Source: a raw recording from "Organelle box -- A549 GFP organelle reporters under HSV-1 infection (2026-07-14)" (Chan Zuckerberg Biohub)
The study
Live A549 human lung adenocarcinoma cells, each well carrying one GFP-tagged organelle marker, are left uninfected or infected with mCherry-tagged herpes simplex virus 1 at MOI 3 and imaged every 3 h on a spinning-disk confocal. The collection allows organelles to be compared with and without infection.

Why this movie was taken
It is one uninfected control field (well B4) of 18 control and 32 infected fields with this marker; it was not chosen for what it shows. Four panels of the same field: top left, GFP-tagged MAP1LC3B, a marker for autophagosomes (maximum projection, which may not span the cells' whole depth); top right, label-free phase, one plane; bottom left, the virus's mCherry channel, one plane (no virus was added to this well); bottom right, Hoechst (DNA), one plane. 0.351 µm per pixel. Seven frames, at 0, 3, 6, 9, 12, 15 and 18 h after virus was added to the infected wells. Cells can move, divide or detach unseen between frames. Fluorescence is shown with gamma 0.7 and fixed contrast; the brightest parts can saturate. Bleaching, drift and focus are not corrected.

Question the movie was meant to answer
Without infection, how do the MAP1LC3B signal, the cells and their nuclei look over 18 h, and does anything change, as a baseline for the infected wells?

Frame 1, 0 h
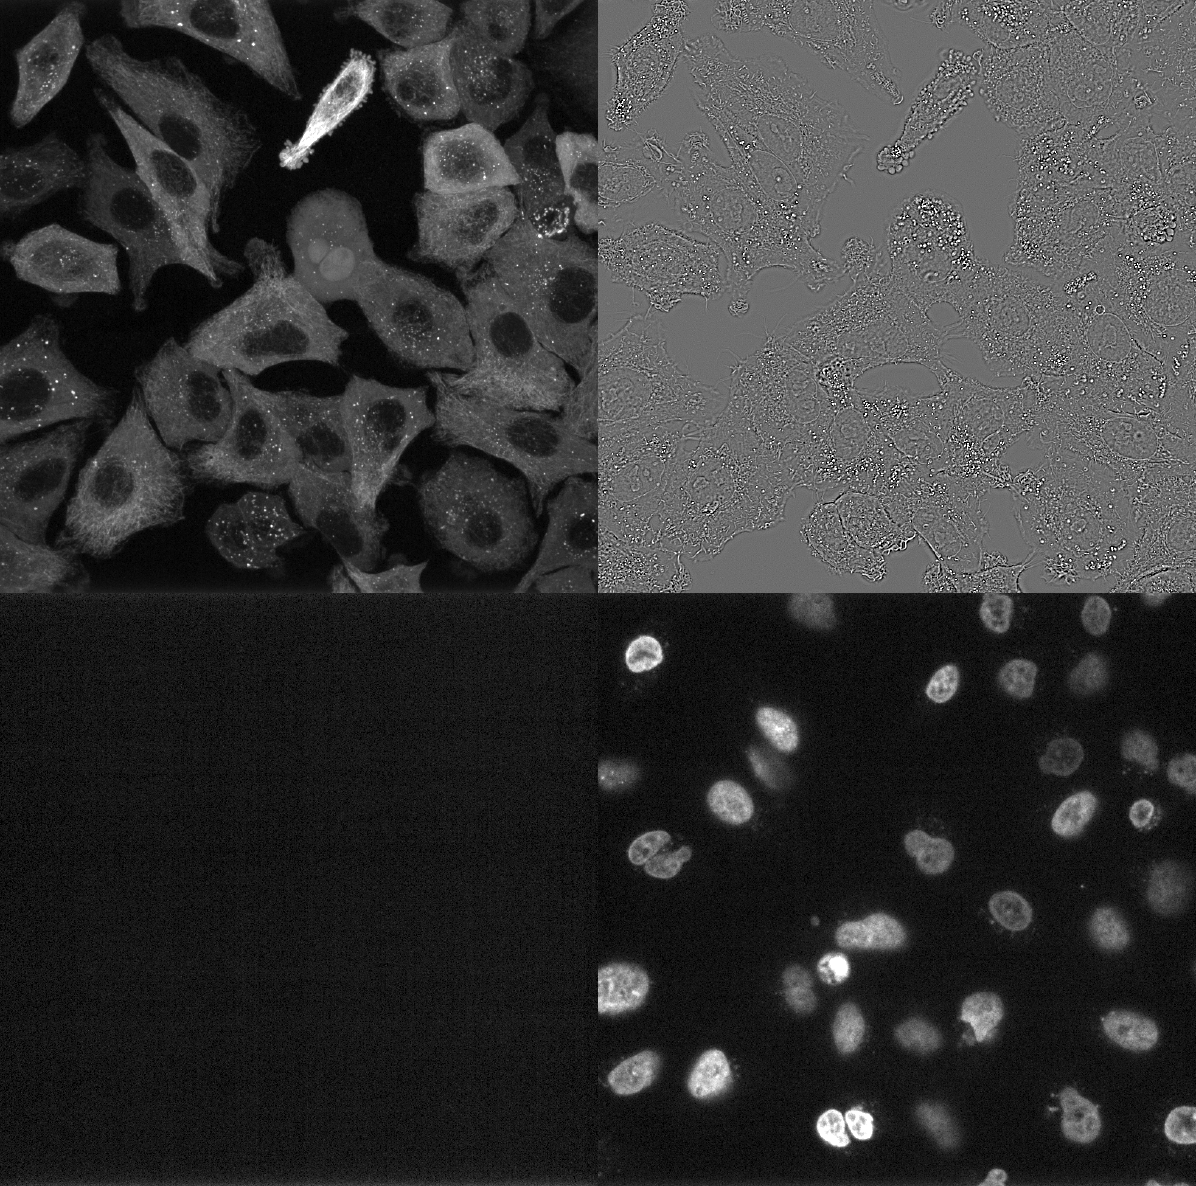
These A549 lung carcinoma cells run basal autophagy, recycling cytoplasm through autophagosomes that fuse with lysosomes. GFP-LC3B reports this in two forms: a soluble pool and a lipidated pool on autophagosome membranes, seen as puncta. Puncta number reflects the balance of formation and clearance, so it does not measure flux, and acidic lysosomes quench GFP. HSV-1 is known to manipulate autophagy, so this uninfected well shows what drifts without virus.

At the start, the cells are mostly spread and attached in a subconfluent layer, covering about 70% of the field. Most hold LC3B around a darker nucleus with scattered puncta, consistent with modest basal autophagy, but levels vary widely. Part of the non-punctate LC3B forms a fine fibrous mesh, probably microtubules, since LC3 binds them (PMC2843706); these fibres are not autophagosomes. One narrow, bleb-edged cell is very bright, perhaps because retraction has thickened it. A rounded, granular cell in the centre instead has LC3B enriched in its lobed nucleus and shows no mesh. Soluble EGFP-LC3 is normally nuclear-enriched in COS-7 and HeLa cells (PMC2843706), so this need not mean stress. A puncta-rich cell near the bottom contains two small, bright nuclei, probably daughters of a recent division, though a binucleate cell is possible. Most nuclei are smooth ovals and some are lobed; one compact, very bright nucleus looks pyknotic, so some death probably precedes the series. The mCherry channel is empty, as expected without virus.

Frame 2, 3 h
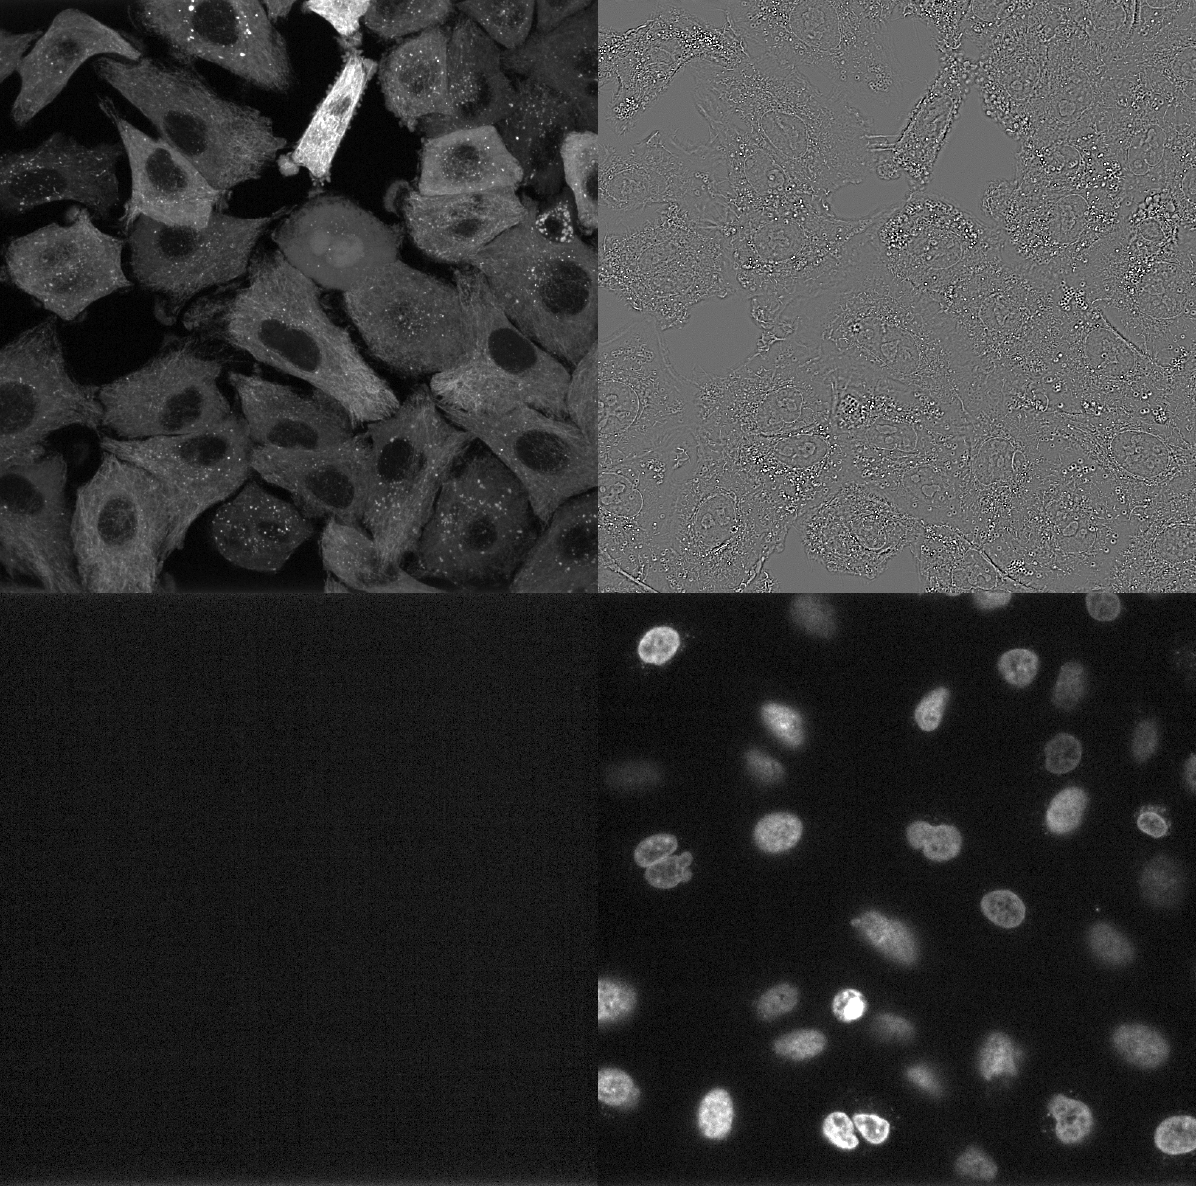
The cells are mainly crawling and re-spreading, as expected of motile A549 cells in a layer with free space: the covered area rises from about 70% to 80% of the field. Basal autophagy continues without a uniform shift. Most cells still hold diffuse LC3B with scattered puncta. The cell at the top edge is an exception: its puncta are now larger and brighter beside the nucleus, from either more autophagosome formation or slower clearance.

The very bright cell is spreading rather than dying: its body has broadened, although small blebs still line its flanks and ends, and LC3B-decorated fibres, probably microtubules, run along its length. It is still bright, so thickness alone is an unlikely explanation; high reporter expression probably contributes. A second bright cell now touches it from the top edge. The central cell with nuclear LC3B has spread wider and kept its lobed nucleus.

The paired nuclei near the bottom remain together inside one outline, which now favours a binucleate cell over recent daughters. The pyknotic nucleus persists, slightly displaced, probably a dead cell carried or engulfed by neighbours. No mitosis is caught, and mCherry stays empty.

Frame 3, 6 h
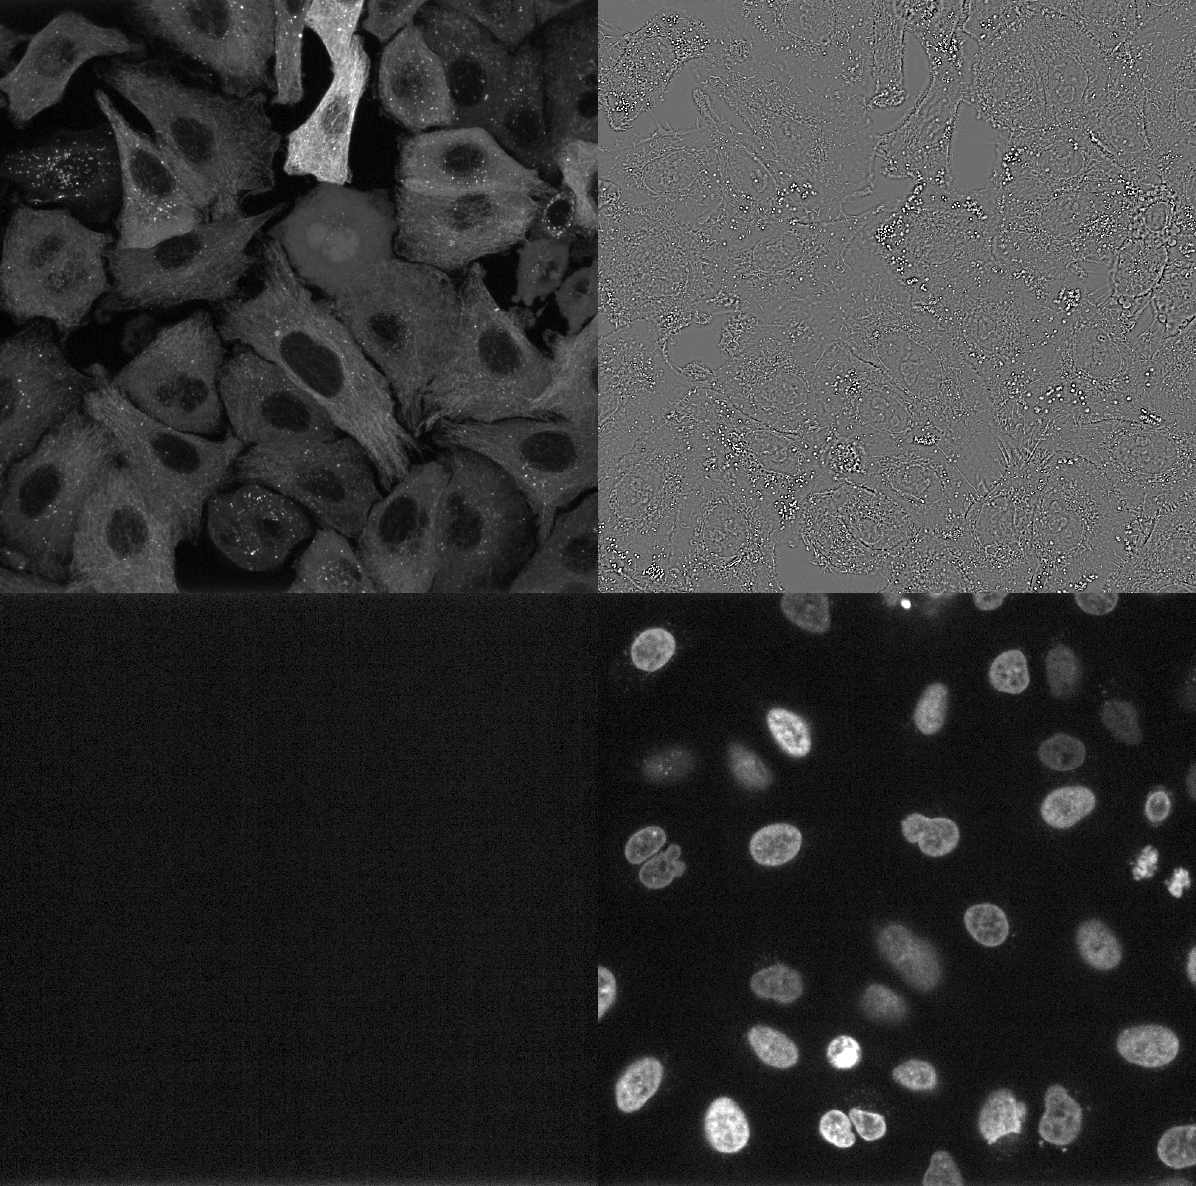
The uninfected cells are still cycling: one has now divided between frames. Near the right edge, the large cell with a broad, pale nucleus at 3 h has been replaced by two small neighbouring cells, each with compact, ragged-edged chromatin. This fits sister cells in late telophase, before the chromatin decondenses and the cells re-spread; paired apoptotic fragments are less likely.

Basal autophagy shifts cell by cell. The top-edge cell has lost the large LC3B puncta it had at 3 h, so that accumulation was transient, probably cleared or quenched in lysosomes. Several other cells, including one at lower right and the paired-nucleus cell at the left edge, also show fewer puncta. A dim cell at the left edge does the opposite: its diffuse LC3B has dropped by roughly a third since 3 h while its puncta brighten and gather over the nucleus. That could be soluble LC3B moving onto autophagosome membranes, though spreading would also dilute the soluble pool. Recovery from handling could contribute to the general dip, but this cannot be tested here.

The bright cell has shed its blebs and broadened at its lower end. The central cell keeps its nuclear LC3B and lobed nucleus, and the binucleate and pyknotic cells persist. A tiny, intense DNA body near the top edge is possibly apoptotic debris. mCherry remains empty.

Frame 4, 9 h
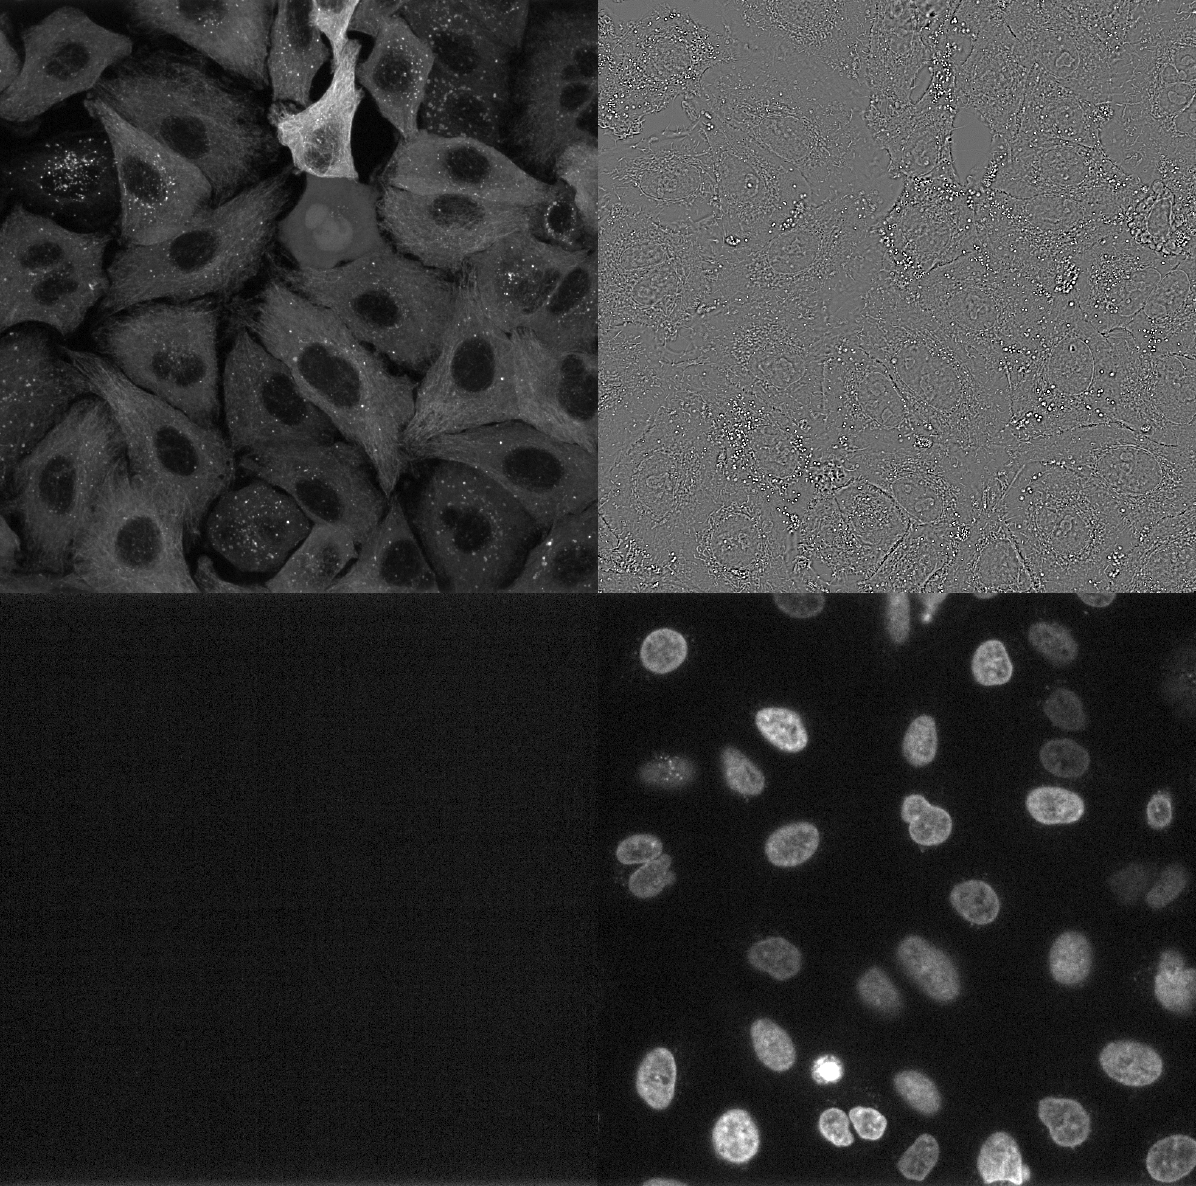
The dividing cell has completed mitosis. The two compact chromatin masses near the right edge are now smooth, pale oval nuclei side by side in re-spread cytoplasm. This supports the telophase reading over apoptosis, since daughters decondense their chromatin and flatten as they re-enter interphase. A bright LC3B cluster now lies beside these nuclei.

Autophagy remains asynchronous, but several cells have gained puncta. The left-edge cell's puncta are brighter while its diffuse LC3B keeps falling; its neighbour has about as many as before, but they have moved from below the nucleus to beside it. Upper-right and lower-right cells are more speckled. The rebound is only partial: across the field, bright puncta are still fewer than at 0 and 3 h, so a lasting settling after handling is not excluded. More formation or slower clearance could explain the cells that gained.

The layer has closed some gaps. The bright cell has narrowed at its middle, while the central cell has drawn in but keeps its nuclear LC3B and lobed nucleus. The pyknotic nucleus has a more compact core with a ragged rim, as expected of continuing breakdown. mCherry remains empty.

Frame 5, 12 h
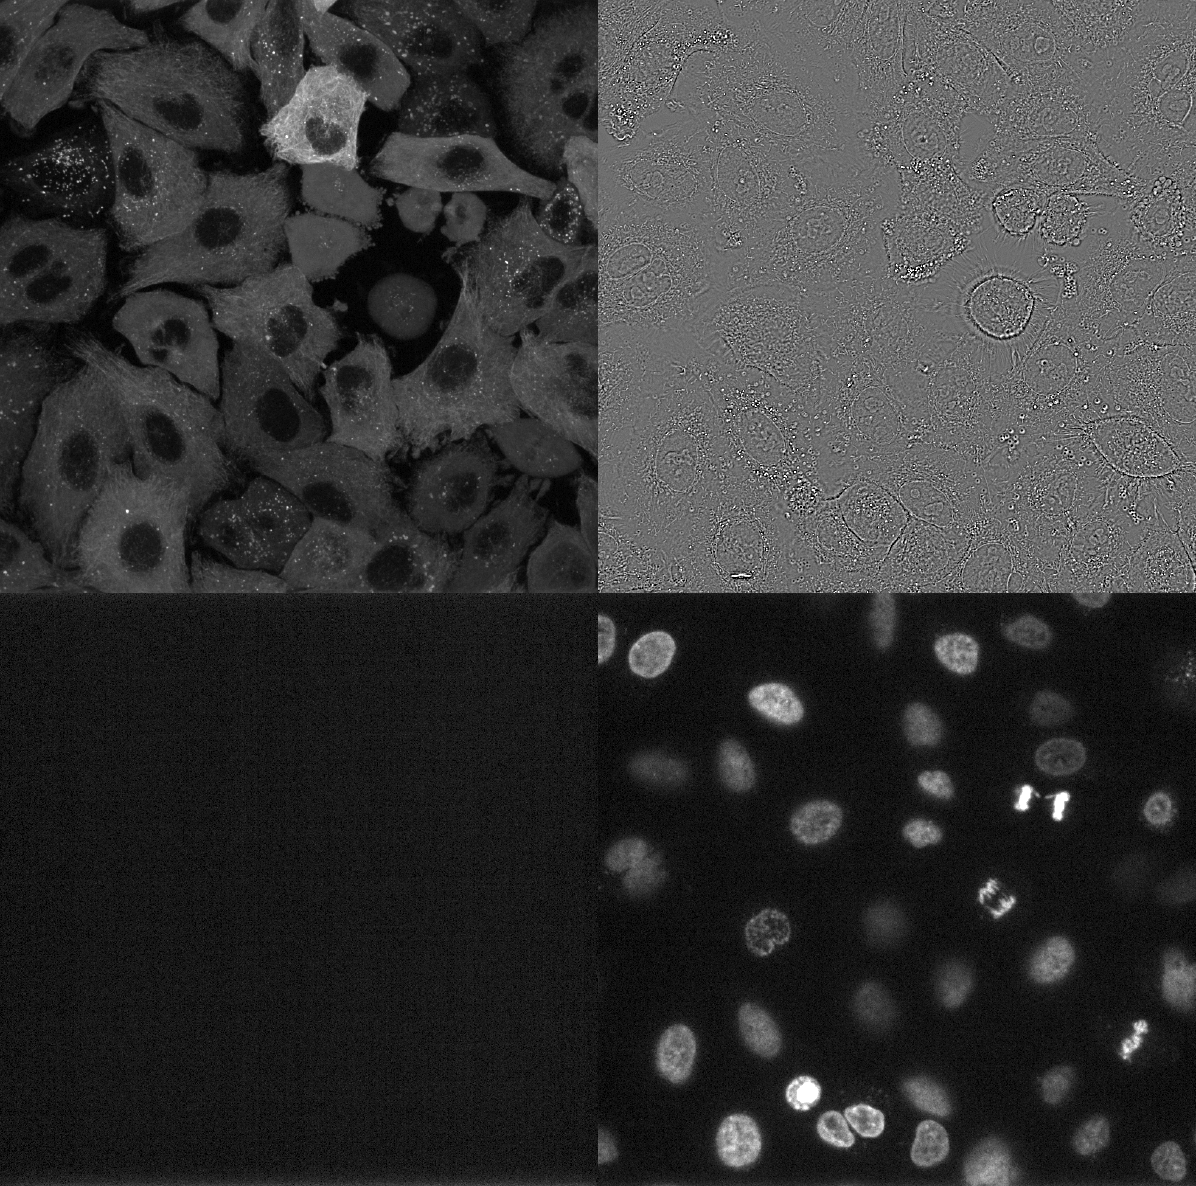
A burst of mitosis shows that this uninfected layer is still proliferating. The central cell has divided into two small cells, each with its own compact nucleus, so its lobed nucleus and nuclear LC3B did not mark a dying cell. LC3B is now nearly even across both daughters (nucleus to cytoplasm about 1.1, against about 1.5 before), probably because nuclear envelope breakdown mixed the nuclear and cytoplasmic pools.

Four other cells are at different stages. One, to the lower left, has thread-like chromatin typical of prophase; one at lower right holds an uneven metaphase-like plate; and a rounded cell tethered by retraction fibres is in anaphase, with strands between its separating chromosomes. A fourth is in late anaphase or telophase, its two halves blebbing and thin chromatin threads trailing inward, so segregation errors are possible.

The rounded cells show mostly diffuse LC3B: the anaphase cell has about 4 detectable puncta, against about 20 in its parent at 9 h, and the fibrous LC3B mesh is lost. This is consistent with the repression of autophagosome synthesis in mitosis shown with earlier markers, although LC3 puncta are a poor test of it (PMC7138195), and rounding dims and blurs puncta. Rounding has reopened gaps. Interphase neighbours keep puncta, the pyknotic nucleus persists, and mCherry stays empty.

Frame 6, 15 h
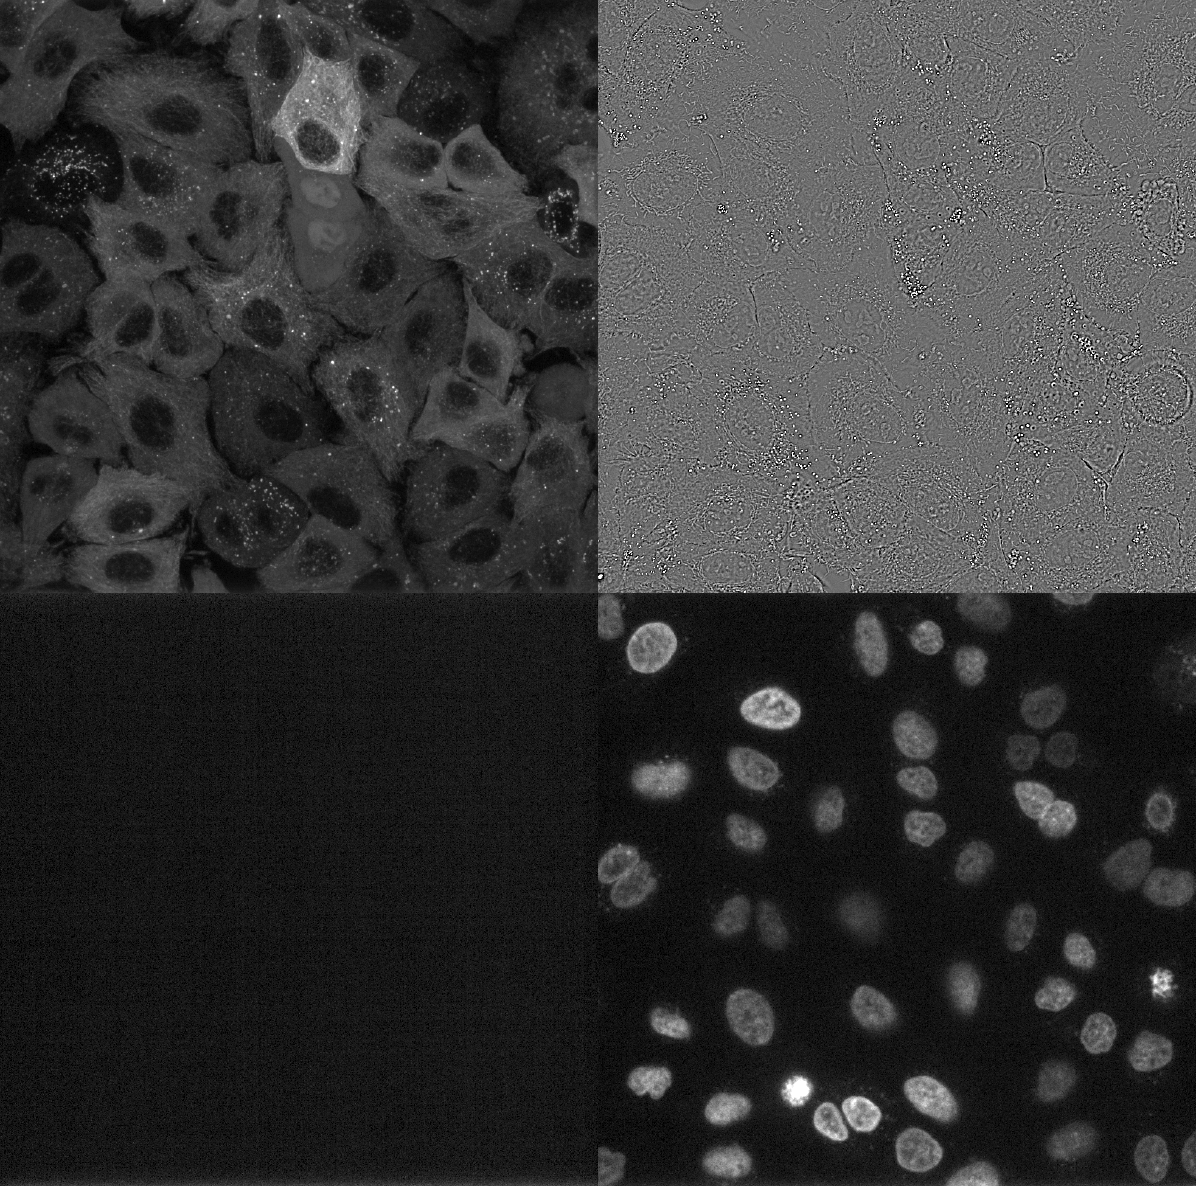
The mitotic wave has largely completed: most dividing cells have returned to interphase, and their re-spread daughters have closed nearly all the gaps. The prophase cell has become two adjoining cells with small oval nuclei. Several interphase cells, including two at lower left and the elongated one below the bright cell, also appear to have divided unseen. The telophase pair with trailing chromatin now has two abutting nuclei, apparently within one outline, whereas the sister cells just above it are already divided by a clear border. Abscission may therefore have failed, though overlapping daughters could look alike. Division continues in a newly rounded cell at the right edge, whose star-shaped chromatin suggests prometaphase.

Both central daughters again hold more LC3B in their nuclei than in their cytoplasm (about 1.3 to 1.4 times). This supports mitotic mixing followed by re-accumulation in the nucleus, and shows that the cause passed to both daughters in this one lineage.

The left-edge, binucleate and small right-edge cells remain the most speckled while many neighbours stay diffuse. Puncta in the left-edge cell have dimmed a little since 12 h and those in the other two are little changed, so the difference between cells is more stable than the level within each. The pyknotic nucleus has collapsed to a ragged core, and mCherry stays empty.

